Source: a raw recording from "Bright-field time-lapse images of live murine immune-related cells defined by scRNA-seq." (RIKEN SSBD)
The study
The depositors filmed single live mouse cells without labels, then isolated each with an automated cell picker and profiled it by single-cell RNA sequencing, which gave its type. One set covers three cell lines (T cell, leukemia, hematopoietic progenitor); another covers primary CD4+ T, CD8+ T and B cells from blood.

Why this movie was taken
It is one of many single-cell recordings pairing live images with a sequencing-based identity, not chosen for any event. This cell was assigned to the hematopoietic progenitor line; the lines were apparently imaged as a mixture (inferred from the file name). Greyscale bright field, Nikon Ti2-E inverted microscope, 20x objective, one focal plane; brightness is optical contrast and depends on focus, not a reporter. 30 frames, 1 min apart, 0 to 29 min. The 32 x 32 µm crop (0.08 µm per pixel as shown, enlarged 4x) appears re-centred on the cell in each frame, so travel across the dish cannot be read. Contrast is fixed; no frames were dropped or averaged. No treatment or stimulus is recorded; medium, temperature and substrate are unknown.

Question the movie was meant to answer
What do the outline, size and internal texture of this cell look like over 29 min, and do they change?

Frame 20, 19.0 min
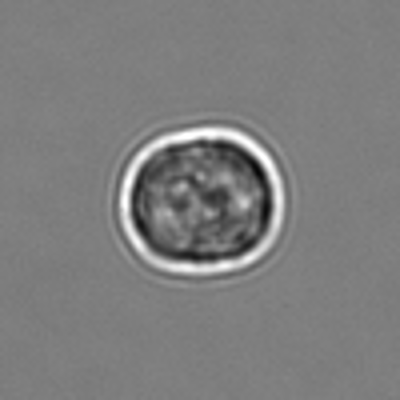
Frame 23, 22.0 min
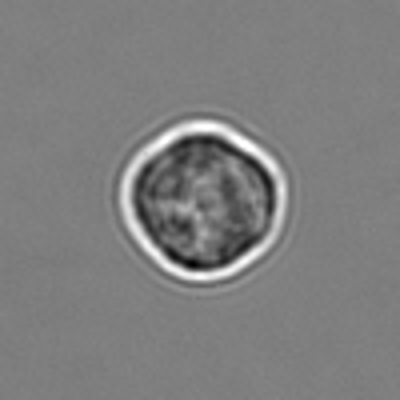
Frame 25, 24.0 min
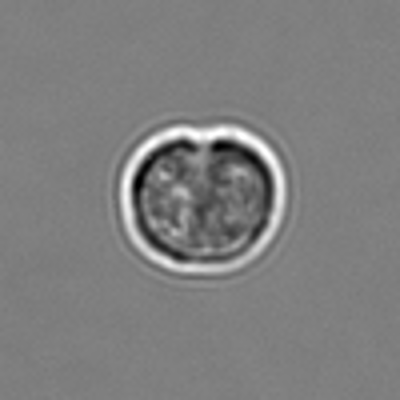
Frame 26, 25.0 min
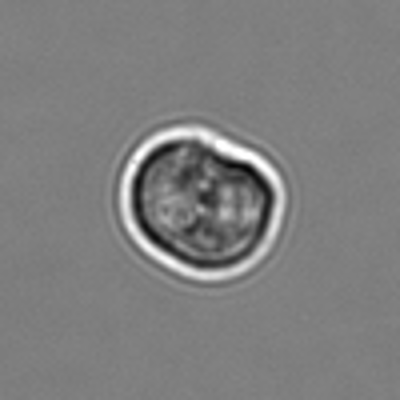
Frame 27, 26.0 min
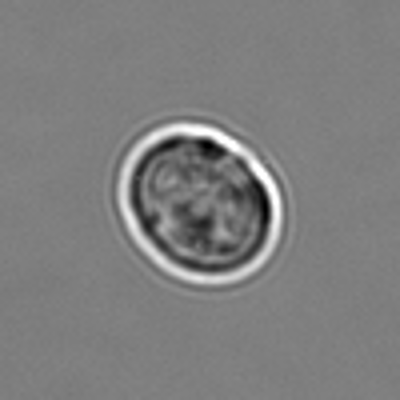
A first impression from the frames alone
One indentation may travel almost halfway round the cell while changing form. Seen: the main indentation is on the upper left flank at 18 min, nearer the top at 20-21 min, at the top at 23-24 min, on the upper right at 25-27 min and on the right flank at 28 min. By eye this is about 150 degrees clockwise in 10 min, a longer path than the 23-29 min stretch in the summary. It is only a faint dent at 19 min and a flat flank at 22 min, so continuity there is assumed. It changes from notch to step, cleft, hollow, crease and waist, which a fixed scar carried by a rigid body would not be expected to do. Known: in other detached cells, deformations can travel with cortical actomyosin flow. Inference: a circulating cortical contraction, slow in-plane turning, or both. A series of separate contractions that happen to follow one another is also possible.

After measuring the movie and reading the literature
Drifting dents in a cell that probably turns
In one floating mouse blood-progenitor cell, surface dents shift clockwise by nearly half a turn in 11 minutes; the cell's interior pattern turns at a similar rate, so the cell is probably slowly turning while dents come and go, though the evidence for turning is modest.

In one cell of one movie, shallow dents in the edge of a round, unlabelled progenitor about 6 um in radius shift clockwise between 18 and 29 min. The test that would settle the cause, labelled cortex or surface beads filmed every few seconds, cannot be run here.

Seen: the dent nearest the path moves 11.9 deg/min (95% bootstrap 8.5 to 14.5), about 160 degrees in all; 8 of 11 steps are clockwise and 3 go back. Shuffled frames rarely give so ordered a path (p=0.006 for this stretch), and most smoothing settings agree. The stretch was chosen because it looked ordered, so these values are optimistic.

A single travelling indentation is not shown. The path is empty in 3 of 12 frames, at 22 min the dents lie to either side of the predicted place, and at 28 min a stronger dent is on the opposite side. Free frame-to-frame matching gives a clockwise step in 6 of 11 pairs. Dents that form and relax repeatedly fit better (inference).

The reader said that interior texture turning at the same rate would point to whole-cell rotation. It does so, modestly. Over lags of 1 to 3 min the interior drifts clockwise at 12-14 deg/min (0 of 1000 shuffles in the inner rings), and after removing 13 deg/min the dent drift is no longer significant (p=0.34). A fixed texture stretched with the real outline does not turn (0 deg/min, 6 of 6 trials).

Against this: with broad patterns removed the combined peak stays at -12 (p=0.010 to 0.047), but the count of clockwise pairs falls to 6 of 11, chance level. Single-lag sign tests fail. 18-23 min alone is not significant. Texture leans the other way in 0-8 min. The changed part of the stretched control drifts 4-10 deg/min clockwise, and a clockwise dent residue of 3-12 deg/min persists in drop-one runs. Turning is therefore the best account, at about 55%, not a proven one; why the cell would turn is untested.

In the one comparable sibling dents do not drift, although unfiltered texture drifts clockwise in two of three windows. Four other movies could not be tested fairly. Cropping and processing cannot rotate a cell; 1-min sampling could hide a faster wave.

The record is silent, and no linked paper was found. The nearest opened paper shows curvature waves at 36 um/min in non-adherent Dictyostelium. What is left as new is one slow, probably passive, drift in one cell.

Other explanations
1. Circulating cortical contraction moving relative to the body, about 18%. For: dents change form; after removing 13 deg/min a clockwise residue of 3-12 deg/min remains in the drop-one runs. Against: that residue is not significant (p=0.34). No actin or myosin signal.
2. Shape-driven optics: the moving deformation refracts a moving pattern into the interior, so texture copies the edge, about 12%. For: orders 1-2 correlate most; filtered pair counts are at chance; residue of the stretching control is -4 to -10 deg/min. Against: filtered texture still peaks at -12; plain stretching gives 0. Refraction itself was not modelled. This would revive rival 1.
3. Unrelated dents lining up by chance, about 10%. For: 3 empty frames, 3 of 11 backward steps, window chosen because it looked ordered. Against: shuffle tests.
4. A fast wave aliased by 1-min sampling, about 5%: 348 deg/min is about 36 um/min here (arithmetic). Cannot be tested at 1 min.
5. Processing artefact, very unlikely: no frames averaged or dropped (record), none duplicated, dents visible in a check. Re-centred cropping shifts a cell but cannot rotate it.

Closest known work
Nearest opened: PMC3305346 (passages): edge-curvature kymographs of non-adherent Dictyostelium; curvature waves at 36 +/- 2 um/min, absent without myosin II. Same: moving curvature features in an unattached cell. Differs: front-to-back convex peaks, about 30 times faster, 4 s sampling, polarised amoeba. Left as new: only a slow dent drift, about 1.2 um/min, in one mouse progenitor-line cell, probably with cell turning.
PMC8982894 (opened, passages): periodic contraction waves travel around mouse blastomeres, followed by curvature kymograph; period 80-150 s. Differs: periodic, embryonic.
PMC12148041 (opened, passages): Drosophila fat body cells deform by stochastic actomyosin waves while swimming. Differs: waves run to the cell rear, labelled actin.
PMC5762918 (opened, passages): about 1 um/s waves in stimulated RBL-2H3 mast cells; ventral cortex, much faster.
PMC12582641 (not opened, abstract): cell body rotation in keratocytes by stress fibres; adherent migrating cell.
No paper on slow turning of loose blood progenitors was found; one search on it returned only physics and a last one was refused, so that part of the literature is barely searched.

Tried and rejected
First outline by inner-edge threshold failed in a few main frames and in most sibling movies; dropped. A first path script returned nothing and was rewritten. Single-pair texture rotation was too noisy; the signal appears only when lags 1-3 min are combined. Synthetic 14 deg turns were recovered on average with up to 80% unrelated texture mixed in. Masking the dent sectors kept the peak at -12, but the mask moves with the dent and may bias itself, so it is not counted as support. My earlier statement that the sibling shows no texture turning was too broad: it rested on later windows, and a check corrects it. Across 4 movies and 3 windows the unfiltered texture test gave p<0.05 in 6 of 12 windows, the filtered test in 2 of 12 (main 18-29 min at -12; plate15_46 9-17 min at 0).

